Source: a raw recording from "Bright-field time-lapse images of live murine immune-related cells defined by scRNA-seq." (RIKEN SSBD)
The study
Single live mouse cells were filmed in bright field, then isolated by an automated cell picker and profiled by single-cell RNA sequencing, which gave each cell its type. One set covers three cell lines (T cell, leukemia, hematopoietic progenitor), imaged as a mixture (inferred from the file name); the other covers primary blood CD4+ T, CD8+ T and B cells.

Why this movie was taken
It is one of many single-cell recordings in a collection that pairs label-free movies with sequencing-defined cell types; it was not chosen for any event. This cell was typed as the T cell line. No treatment, stimulus or control is recorded; medium, temperature and substrate are unknown. Greyscale transmitted light, Nikon Ti2-E, 20x objective, one focal plane; brightness is optical contrast and depends on focus, not a reporter. 30 frames, 1 min apart, 0 to 29 min. The field is 32 x 32 µm, enlarged 4x to 0.08 µm per pixel, so fine detail is interpolated. Contrast is fixed and no frames were dropped or averaged. The crop appears to be re-centred on the cell in each frame (inferred), so travel cannot be read.

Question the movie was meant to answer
What do the outline, size and internal texture of a single live cell of this type look like, and do they change over 29 min?

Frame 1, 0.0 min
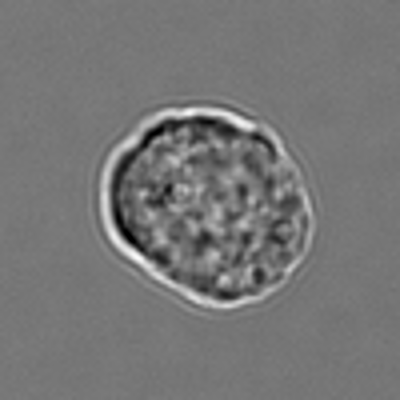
This is a single mouse T-cell-line cell, later identified by its own transcriptome. Cells of such lines generally divide continuously and carry a large nucleus within a cytoplasm packed with mitochondria, vesicles and ribosomes. Beneath the membrane, an actin-myosin cortex holds the cell round against internal pressure. Where that cortex loosens or actin polymerises, the surface can bulge or ruffle, and polarised T cells use such changes to crawl. The recording asks how stable shape, size and texture are over 29 min without a recorded stimulus; contrast comes only from refractive index and focus.

The cell now looks intact and close to round, with a continuous boundary and no long protrusion or division furrow. It measures about 16-17 µm across, far larger than a resting primary mouse T cell (roughly 6-8 µm), which fits a growing, cycling line. Its cortex is not evenly tensed: the outline has shallow indentations and a flattened flank. On one side the thick, high-contrast rim gives way to a faint, thin edge around a broad bulge, probably a lower or spreading margin, though tilt relative to the focal plane could look similar. Granular organelles fill the interior, reaching into that bulge, and no nuclear border can be assigned confidently. Whether the bulge is active needs later frames.

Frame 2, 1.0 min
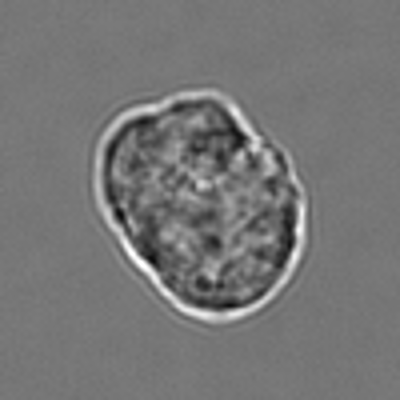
Within one minute the cell has remodelled its outline, so its cortex is mechanically active rather than holding a fixed sphere. The cell is now longer, roughly 18-19 by 15 µm, with a flattened flank and, opposite it, a sharper indentation beside a blunt shoulder. Its projected area is about 10% larger, too quick a change for growth; the cell has more likely become flatter or turned a longer profile toward the viewer, so cytoplasm was redistributed and volume cannot be read. Probably actomyosin is pulling in at the indentation while neighbouring, less tense cortex is pushed outward, as in the shape changes of unattached or weakly attached lymphocytes. Most of the former faint-edged bulge now has a thick, high-contrast rim, and only a short thin stretch remains next to the indentation; this weakens the earlier idea of a lasting spreading margin.

The granular organelles have changed pattern so much that none can be followed reliably. Cytoplasmic flow could do this, but so could the cell rolling or shifting through focus, which could also account for part of the outline change. The indentation lies on one side only, so it is not evidence of division.

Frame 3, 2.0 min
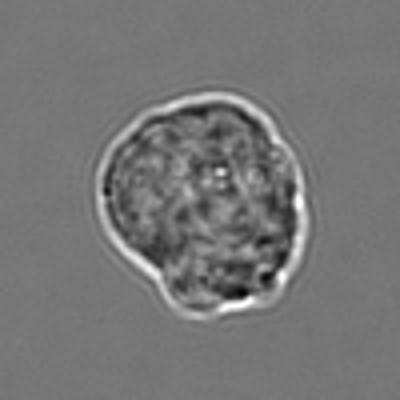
The cell has moved its main deformation to another part of the cortex, so contraction seems to be shifting around the surface rather than staying at one site. The sharp indentation of a minute ago has relaxed to a shallow dent, and the cortex beside it has rounded out. The flattened flank has meanwhile bent into a notch, beyond which the end of the cell has changed from a smooth curve into two blunt lobes with a dip between them.

Probably the cortex tightens locally at the notch and dip, and internal pressure pushes softer neighbouring membrane outward. These lobes could be broad blebs or the start of a uropod-like rear, but one frame cannot separate those, and rolling could bring a different profile into view. Strong-contrast organelles lie close behind the lobes, so cytoplasm fills this end. The notch has no matching partner opposite, so this is still not a division furrow. One highly refractile granule near the centre, perhaps a lipid droplet or vesicle, may be the spot seen earlier, now sharper in focus.

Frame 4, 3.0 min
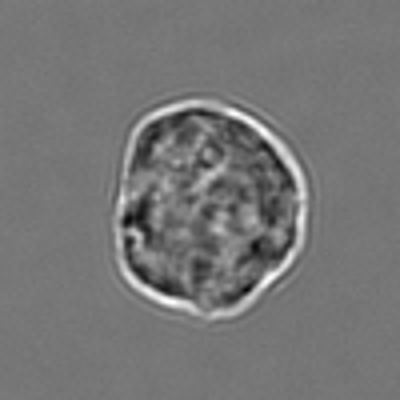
The cell has pulled most of its lobes back in and become more compact, so those bulges were short-lived. The notch and the dip between the two lobes are gone; that end now narrows to one small blunt bump with shallow dents beside it. Probably new cortical actin formed under the bulging membrane and myosin drew it inward, as in bleb retraction, which in other cells takes about a minute or two. This weakens the idea of a forming uropod. The cell now spans about 17 by 15 µm, and its projected area looks slightly smaller. It may have become taller or turned, so volume loss need not follow.

One flank is now straight with a thinner rim, and a curved, high-contrast structure lies just beneath it, perhaps a membrane fold or a vesicle. The refractile granule is no longer distinct, and a ring-edged body and a pale streak appear nearby. Neither can be matched to earlier organelles, so internal flow, rolling and focal shift all remain possible.

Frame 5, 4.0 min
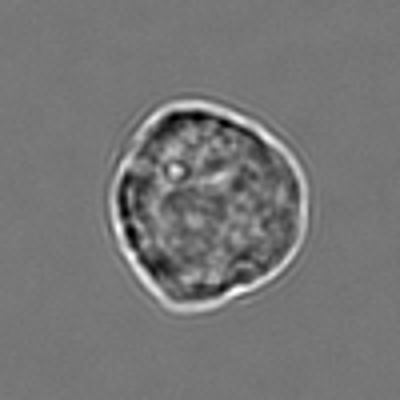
The cell keeps reshaping its cortex without growing a lasting protrusion. The straight flank has bowed outward, and the small terminal bump has given way to a blunt corner with a shallow dent beside it. At about 17 by 16 µm, its projected area is much the same, which fits cytoplasm being redistributed as cortical tension shifts. The curved structure under the flank is gone, but a similar arc now lies inside the dent. Both are perhaps transient membrane folds where the surface buckles inward, although rolling could also bring a fold into view there.

The ring-edged body is probably the sharply refractile, dark-ringed granule now about 3 µm away, perhaps a lipid droplet or vesicle. The pale streak near it may also have persisted, tilted differently. If both matches hold, their separation grew and the streak turned opposite to the granule's shift, so simple in-plane rotation cannot explain it. Cytoplasmic flow or out-of-plane rolling could.

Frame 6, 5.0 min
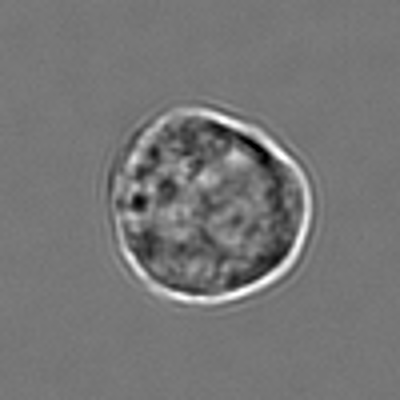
The cell has smoothed one end while drawing in cortex elsewhere, so its deformations still last only about a minute. The blunt corner and adjoining dent have rounded into an even curve, and the arc inside the dent has gone, which fits a shallow membrane fold being flattened out, though rolling could hide it. The flank on the opposite side is now flatter and slightly concave. Local actomyosin tension probably relaxed at one site and rose at the other. The cell spans about 16 µm each way, a little more compact, with no sustained protrusion.

Several dark granules now lie near a thin-rimmed margin, beside a smoother, rounder region that could be an off-centre nucleus, though no envelope is clear. They may be vesicles or lipid droplets. The bright granule is gone or has changed contrast; one dark body could be it at another focal depth, but the match is uncertain. Together, the thinned rim and changed granules make rolling or a focal shift a strong alternative to organelle transport.

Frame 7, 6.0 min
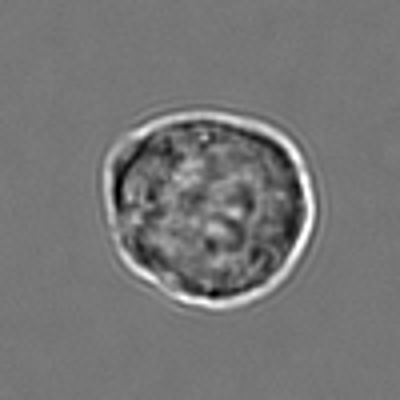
The cell has relaxed the slightly concave flank and begun drawing in cortex elsewhere, continuing the minute-scale shift of local tension. That flank now bows outward, the thin-rimmed margin has become a blunt, well-defined shoulder, and a shallow dent has appeared between that shoulder and the cell's lower end. The cell spans about 17 by 16 µm and its projected area looks about 10% larger, partly perhaps because the former thin margin was hard to delimit. Probably pressure fills out the relaxed cortex while actomyosin pulls at the new dent. The dent is shallow and one-sided, with no sign of division.

Most dark granules beside the former thin margin have vanished or changed contrast together, which favours rolling or a focal shift over separate transport of each one. Within the smoother region suggested as the nucleus, curved dark bands now surround two bright patches, with a faint pale line along one side. These could be nuclear folds, nucleoli or overlying vesicles; the line might be part of the envelope, but it does not close, so the nucleus remains unconfirmed.

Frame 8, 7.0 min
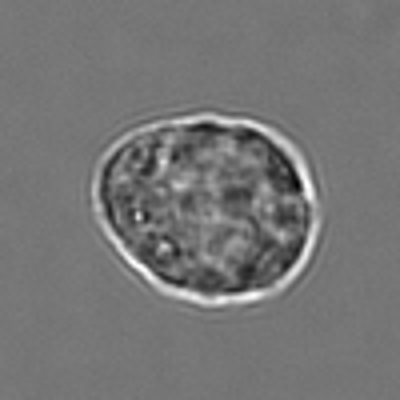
The cell has pushed one end outward while drawing its sides slightly closer, lengthening to about 18 by 15 µm with little clear change in area. The blunt shoulder has broadened into a smooth, rounded end, and the dent beside it has opened into a nearly straight flank. Probably tension eased at that end and pressure moved cytoplasm into it. Granular organelles fill it, unlike a thin, organelle-poor lamellipodium. At the opposite end, the rim thins over a small bulge and the dark layer beneath it is interrupted, perhaps an early bleb, though local tilt could look similar.

The paired bright patches and dark bands in the suspected nucleus have given way to a thin dark arc beside a paler area. That argues against stable nucleoli in focus, but does not exclude a nucleus. Two refractile bodies now stand out near the straight flank, perhaps vesicles or lipid droplets. Pale streaks near the opposite margin seem to persist; if so, the cell did not roll far, and internal flow or focal shift explains more of the change.

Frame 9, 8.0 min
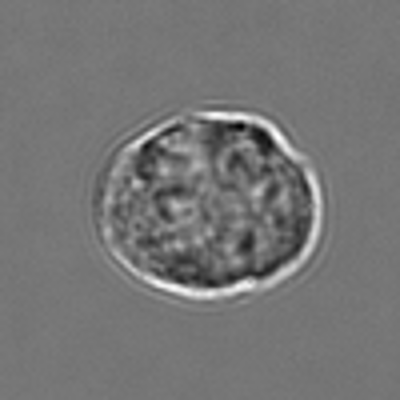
The cell has drawn in cortex on both sides of one end, leaving a broad, rounded cap between two shallow dents about 11 µm apart. The cap includes the small thin-rimmed bulge of a minute ago, which now has a thick, continuous rim. Probably the cortex tightened at the dents while pressure held the softer end between them outward. Granular organelles reach into the cap, so this is not a freshly inflated, organelle-free bleb. The dents are paired but shallow and off-centre, and no chromosome plate is visible, so they are weak evidence for a division furrow.

At the opposite end, the recently widened margin has lost its thick rim and looks thin and faint, perhaps thinner or tilted out of focus. Overall size is nearly unchanged, about 17.5 by 15 µm. The two refractile bodies, pale streaks and thin arc cannot be followed; a dark C-shaped band and a compact dark body now stand out instead. This weakens the earlier suggestion that the cell had not rolled far.

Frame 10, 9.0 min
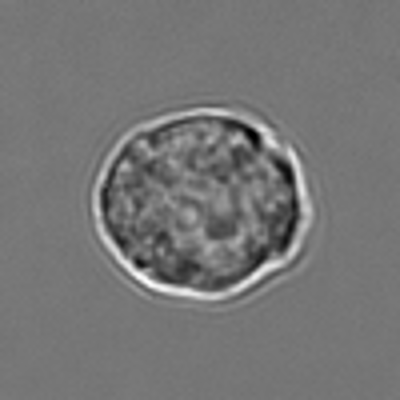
The cell has held the same two dents beside its end cap for a second minute and tightened one of them, so this constriction has outlasted most earlier deformations. One dent is now a sharp notch with a broken rim; the other remains shallow. They lie slightly closer together, about 10 µm apart, and the cap between them has changed from a smooth curve to a blunt angle. Probably actomyosin is still pulling at the notch, folding the membrane inward, while the cap cortex has stiffened or been drawn flatter. Because the cap is small and the dents are unequal, division remains unlikely. A uropod-like rear becomes slightly more plausible if the constriction lasts.

The opposite end has regained a thick, continuous rim, so its faint margin was brief, whether from thinning or tilt. Overall size is nearly unchanged. Near the centre, a ring-edged body about 2 µm across now lies beside a broad dark body. They could be vesicles or nucleoli, but matching them to the earlier C-shaped band and compact dark body is uncertain.

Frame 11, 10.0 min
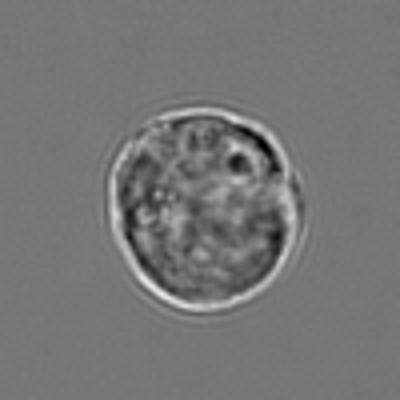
The cell has largely lost the end cap and both dents, rounding up to about 15-16 µm across. The constriction therefore lasted only about two minutes, which weakens the uropod-like rear and offers no support for division. Probably actomyosin drew the cap cortex inward while tension evened out around the cell. A thin, faint crescent remains outside the thick rim where the cap was, beginning at a small step near the former notch. It could be a remnant of the cap lying above or below focus, or a shallow new bleb. The projected area looks slightly smaller, but a rounder cell may simply be taller, so volume loss need not follow.

The ring-edged body and broad dark body are gone from the centre. A compact dark body about 1.6 µm wide, with a bright surround, now lies near the former notch, and small refractile granules cluster on the opposite side. These are perhaps vesicles or lipid droplets. With the rim also thin and broken on one shoulder, rolling or a focal shift probably contributed.

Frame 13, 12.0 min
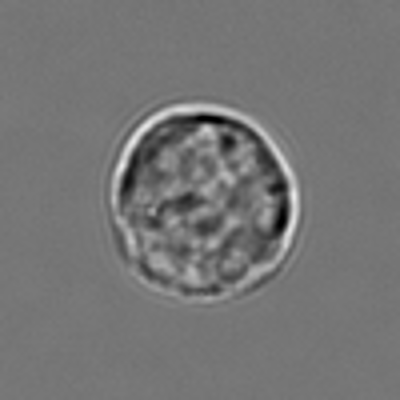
The cell absorbed or filled the faint crescent, then formed a broader, thin-edged cap at another end while staying about 15-16 µm across. At 11 min the crescent ran farther along the flank and the outline became slightly angular; by 12 min that flank had one thick rim again. Spreading before disappearing fits a shallow, short-lived bleb somewhat better than a shrinking remnant of the old cap.

The new cap lies between two steps about 12 µm apart. At each step a bright line continues inside a fainter outer edge, perhaps old cortex left behind as membrane lifted away, or a fold. Granular organelles reach the middle of the cap, so it is not simply an empty bleb, and tilt could also thin its rim. The unequal steps do not indicate division.

A compact dark body near the far end may be the one seen at 10 min, but it blurred in between. A ring-edged body near the cap and a dark central band are newly distinct; flow, rolling or focus could explain them.

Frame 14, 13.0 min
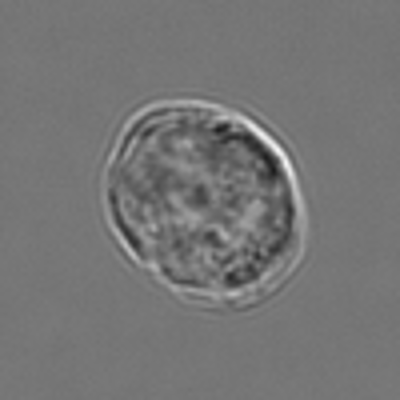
The cell has stretched to about 18 by 14.5 µm and lifted thin-edged margins at both ends, with flattened flanks between them. Probably the flank cortex tightened and pressure pushed out the softer ends. At the end nearest the former cap, a pale crescent up to about 2 µm wide lies outside the granular cytoplasm. Its lack of obvious organelles fits membrane lifting off the cortex, as in a bleb, better than the granule-filled cap did a minute ago. The opposite end has a second line inside its outer edge, perhaps old cortex or a fold. Tilt or a focal shift could also produce double edges.

In other cells, blebs at both poles accompany anaphase, but the only notch here is small and one-sided, and no separated chromosomes are visible, so division remains unsupported.

Small dark granules now crowd behind the pale crescent, perhaps vesicles held back by remaining cortex. The compact dark body, ring-edged body and central band cannot be followed, and the softer interior suggests focus changed too.

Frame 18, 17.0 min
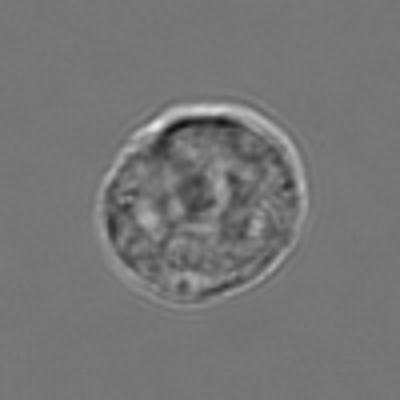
The cell spread into a larger, thin-edged outline for about three minutes, then became more compact. Between 13 and 14 min its projected area grew by about 12%, to about 17.5 by 16 µm, and a pale crescent widened along one flank with few organelles inside, as expected where membrane detaches from cortex. By 15 min double edges ran along both sides, and at 16 min the cell had lengthened to about 18 by 15 µm, with small granules between the two lines at one end. Cytoplasm may have passed the old cortex and filled a bleb before new actomyosin retracted it. The expansion supports some real spreading or lifting of the margin, but edge contrast was low throughout and the second lines ran along much of the outline, so a flatter cell with a thin skirt, tilt or defocus could give the same picture.

At 17 min the cell is about 17 by 16 µm, shorter than a minute ago but still broader in area than at 12-13 min, so retraction is incomplete. One side has a thick rim, while a faint margin remains near the opposite end. No furrow has formed.

A broad dark body about 3 µm wide now sits centrally beside a pale curved band. It could be a nucleolus or an overlying vesicle cluster, but it was not distinct a minute ago, so focus or rolling may have revealed it.

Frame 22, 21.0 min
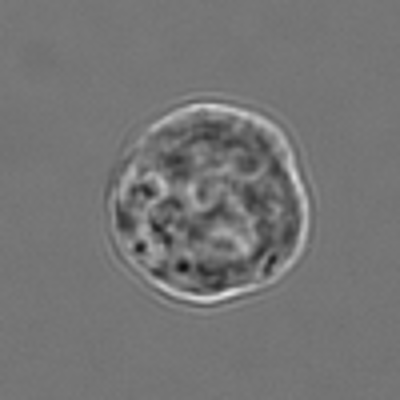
The cell stayed spread for another minute, then drew in to a smaller outline with only brief, shallow deformations. At 18 min it was among the broadest of the recording so far, about 17.5-18 by 16.5-17 µm, with a blunt corner beside a dent and a faint outer line still following one flank, so the lifted or spread margin had not fully gone. By 19 min the corner had rounded out and a single rim had returned, probably as cortical tension evened out; by 20-21 min the projected area had fallen by about 15%, to roughly 16 µm across. A drop this fast more likely reflects rounding up, with a taller cell, than loss of volume. By 21 min two new dents flank a low bulge, without a furrow or lasting protrusion.

A pair of refractile bodies, perhaps lipid droplets or vesicles, probably persists beneath that bulge from 18 to 21 min, moving no more than about 3 µm and turning from bright to dark. If it is the same pair, extensive rolling is unlikely here, and the contrast reversal points to a change in height or focus. Organelles elsewhere also sharpened as the rim thinned.

At 20 min double edges returned along much of the outline without clear outward expansion, so some earlier double edges read as blebs were probably optical. The broad central dark body did not stay distinct, leaving its nucleolar identity unsupported.

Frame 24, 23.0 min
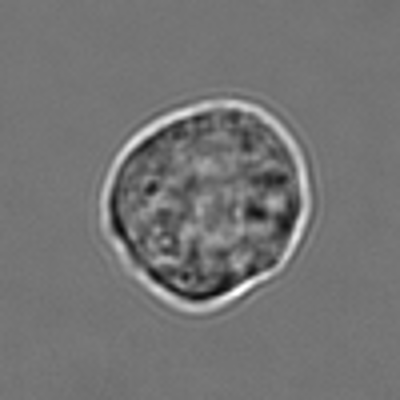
The cell probably pushed out a brief bleb, then reshaped that end into a broader, granule-containing corner. At 22 min a low, thin-edged bump about 4 µm wide protruded between two small steps, with few distinct organelles inside, as expected where membrane lifts off a weak patch of cortex. By 23 min the narrow bump is gone; the end is wider, has a continuous thick rim and lies between two shallow dents about 12 µm apart. Cortex may have reassembled under the bleb while neighbouring actomyosin tightened, though focus also changed. The cell spans about 17 µm, with no furrow developing.

A dark granule near one flank probably stayed within about 1 µm across these three frames, which argues against extensive rolling. The refractile pair followed earlier is no longer distinct. A pale, straight-sided central region appeared at 22 min and faded; it might be part of the nucleus, but it is too transient to identify.

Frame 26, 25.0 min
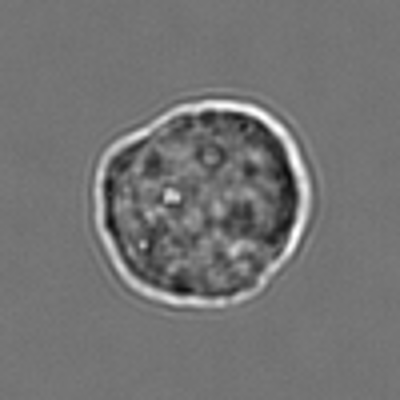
The cell first evened out its surface, then drew in cortex at new sites, so local tension is still being built and released within about a minute. By 24 min the granule-filled corner had rounded off and only a slight dent remained. By 25 min a shallow dent had formed beside a blunt shoulder, with a small notch almost directly across the cell. A pale line runs inward from the dent behind the shoulder, perhaps a membrane fold or old cortex beneath a shallow bleb. The cell still spans about 17 by 16 µm. Opposed indentations could suggest a furrow, but they are shallow, unequal and new, with no chromosome plate or separated chromosomes visible, so shifting cortical contraction is likelier.

The dark granule followed earlier may be the refractile body that is bright at 24 and 25 min, moving about 2 µm each minute. A second bright granule may have become the ring-edged body, about 2 µm across. If so, both shifted in broadly the same direction, favouring shared cytoplasmic flow or slight rolling, with changing focus altering their contrast.

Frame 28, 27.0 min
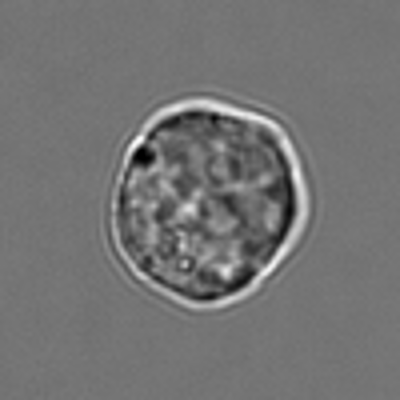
The cell released both opposed indentations by 26 min and stretched along one axis to about 17.5-19 by 15-16 µm, then shortened and pulled in new sites by 27 min, so the indentations were not an early furrow. At 26 min the dent, blunt shoulder and pale line behind it vanished together as that flank bowed smoothly outward, while a small corner with a second inner line, perhaps a shallow bleb or fold, appeared at one end of the long axis. That corner then flattened, leaving an angular outline about 17 by 16 µm across with straighter facets. The stretch came with almost no change in projected area, so pressure probably moved cytoplasm toward the ends, and several cortical patches then tightened at once with rounded corners between them.

The ring-edged body may have become a bright granule about 1 µm away at 26 min, and the central refractile body also probably persisted, which argues against extensive rolling in that first minute. By 27 min neither match is secure. A very dark body about 1.7 µm wide now lies against the membrane beside a small step. It resembles the body near the former notch at 10 min and could be a vesicle, a lipid droplet or folded membrane, newly brought into view by flow, rolling or focus.

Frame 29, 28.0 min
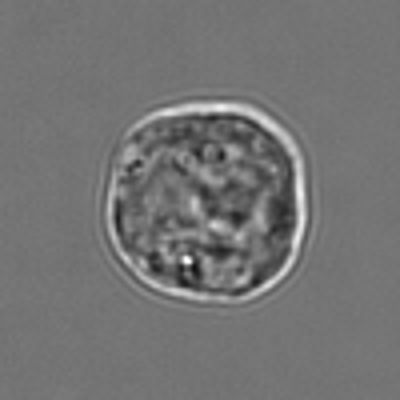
The cell has evened out its two axes, to about 16-17 µm each way, but not its surface tension: the outline is now squarish, with straight stretches along several sides and blunt corners between them. The angular facets of a minute ago have therefore moved rather than disappeared. The corner on one flank has flattened, and the shoulder beside the very dark body has bowed outward by roughly 1 µm, erasing the step there. Probably cortex relaxed at that shoulder and pressure filled it while cortex elsewhere was drawn flatter; the rim there is thin and faint, so tilt may contribute.

The very dark body has given way to two small dark granules nearby. It may have been a granule cluster or fold seen out of focus rather than one large droplet. Near the opposite margin, a small ring-edged granule stayed within about 0.5 µm and became much brighter, and a dark granule about 2.5 µm from it also probably persisted. Together they argue against extensive rolling and favour a small height or focus change. A smoother area partly bordered by a pale line could be nucleus, but the border does not close.

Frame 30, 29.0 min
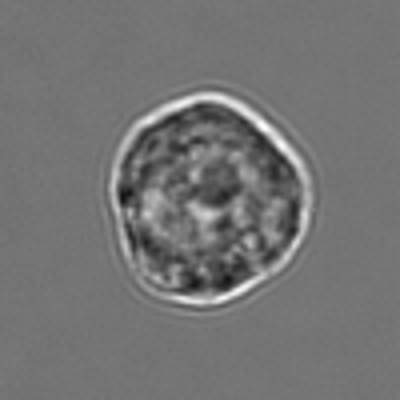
The cell has again changed where its cortex is drawn flat, turning the squarish outline of a minute ago into a pointed one about 17 by 16 µm across. Two flanks have flattened to either side of a blunt corner, and shallow dents have formed on the opposite flank and near the far end. Probably several actomyosin patches tightened together while pressure filled the corners between them. A second line inside the edge next to one dent may be a fold or slightly lifted membrane, though tilt could also produce it.

The bright ring-edged granule and the smooth, partly bordered area are no longer distinct. A dark body about 3.5 µm wide now sits centrally above a pale crescent, resembling the one at 17 min. A nucleolus or vesicle cluster passing through focus could explain both, but they cannot be linked.

Over 29 min, the cell's projected area fluctuated by roughly 10% around its mean, broadest at 1-2 and 14-18 min, with no net growth or shrinkage. Its outline and texture changed almost every minute, without division, sustained polarity or a lasting protrusion. Part of the texture change probably reflects rolling or focus.

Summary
A lymphoid cell's shape reflects the balance between internal pressure and tension in the actomyosin cortex beneath its membrane. Where the cortex tightens the surface is drawn in, and where it weakens or detaches the surface can bulge. This T-line cell probably shifted such contractions around its surface throughout, although no cortical protein was imaged. It indented on one side at 1 min, formed two lobes at 2 min and had mostly withdrawn them by 3 min. Paired dents framed an end cap at 8-9 min, and by 10 min the cell was nearly round. The longest episode ran from about 13 to 18 min: thin margins and double edges, probably partly blebs and partly optical, appeared at both ends, and the projected area rose by about a fifth between 12 and 14 min before falling back by 20-21 min. Brief dents and corners followed, with a short stretch at 26 min, a squarish outline at 28 min and a pointed one at 29 min. Granules changed contrast and position, through some mixture of cytoplasmic flow, rolling and focal change. The cell did not divide, lyse or hold a polarised shape.

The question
The movie answers this partly. The outline is clear: a continuous, roughly round boundary with shallow dents and blunt corners. Its shape still partly resembles itself after one minute, but not after three. Size is fairly clear: usually 15-18 µm across, up to about 19 µm at 1 and 26 min, with area varying by about 10% around its mean and no sustained growth or shrinkage. Volume is unknown because cell height was not measured. Texture is granular throughout, but the overall pattern did not carry over from one minute to the next, apart from a few single granules; this cannot be assigned to the cell alone because focus and rolling also vary. No nucleus was identified. One cell cannot show what is typical of this line. Two other cells of the line filmed the same way were somewhat smaller in outline, and they also dented and bulged from minute to minute, as did a hematopoietic progenitor-line cell, so restless shape is not peculiar to this cell or to T-line cells.

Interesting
1. The cell's dents usually lasted one or two minutes and reappeared elsewhere. This could mean that cortical contraction repeatedly builds and releases. I am fairly sure of the shape changes, which are faster than the interval resolves well, but not of myosin's role. Bleb growth takes 10-30 s and retraction 1-2 min in other cells (PMC4632591), so minute spacing would miss most growth phases. Imaging labelled actin and myosin every few seconds, with and without a myosin II inhibitor, would test it.

2. Thin, organelle-poor margins appeared from 10 to 16 min, as if membrane had lifted off the cortex. The wider area at 14-18 min favours real spreading or lifting, but edge contrast was unusually low at 13-17 and 20-21 min, and the double edges at 20 min came without clear expansion. Confidence is low to moderate. Membrane and actin labels in three dimensions would separate blebs, a flattened skirt and defocus.

3. The interior pattern changed more completely than the outline. The outline kept a weak resemblance over one minute while the granular texture kept almost none, and turning the pattern within the image plane did not recover it in most frames. This could mean out-of-plane rolling, vigorous cytoplasmic mixing or a changing focal height; single granules that stayed within about 1 µm over some minutes speak against constant rolling. No flank stayed granule-rich through the movie, so an organelle-rich pole is not supported. Confidence is moderate for the pattern, low for the cause. Nuclear, centrosome and lysosome labels in z-stacks would test this.

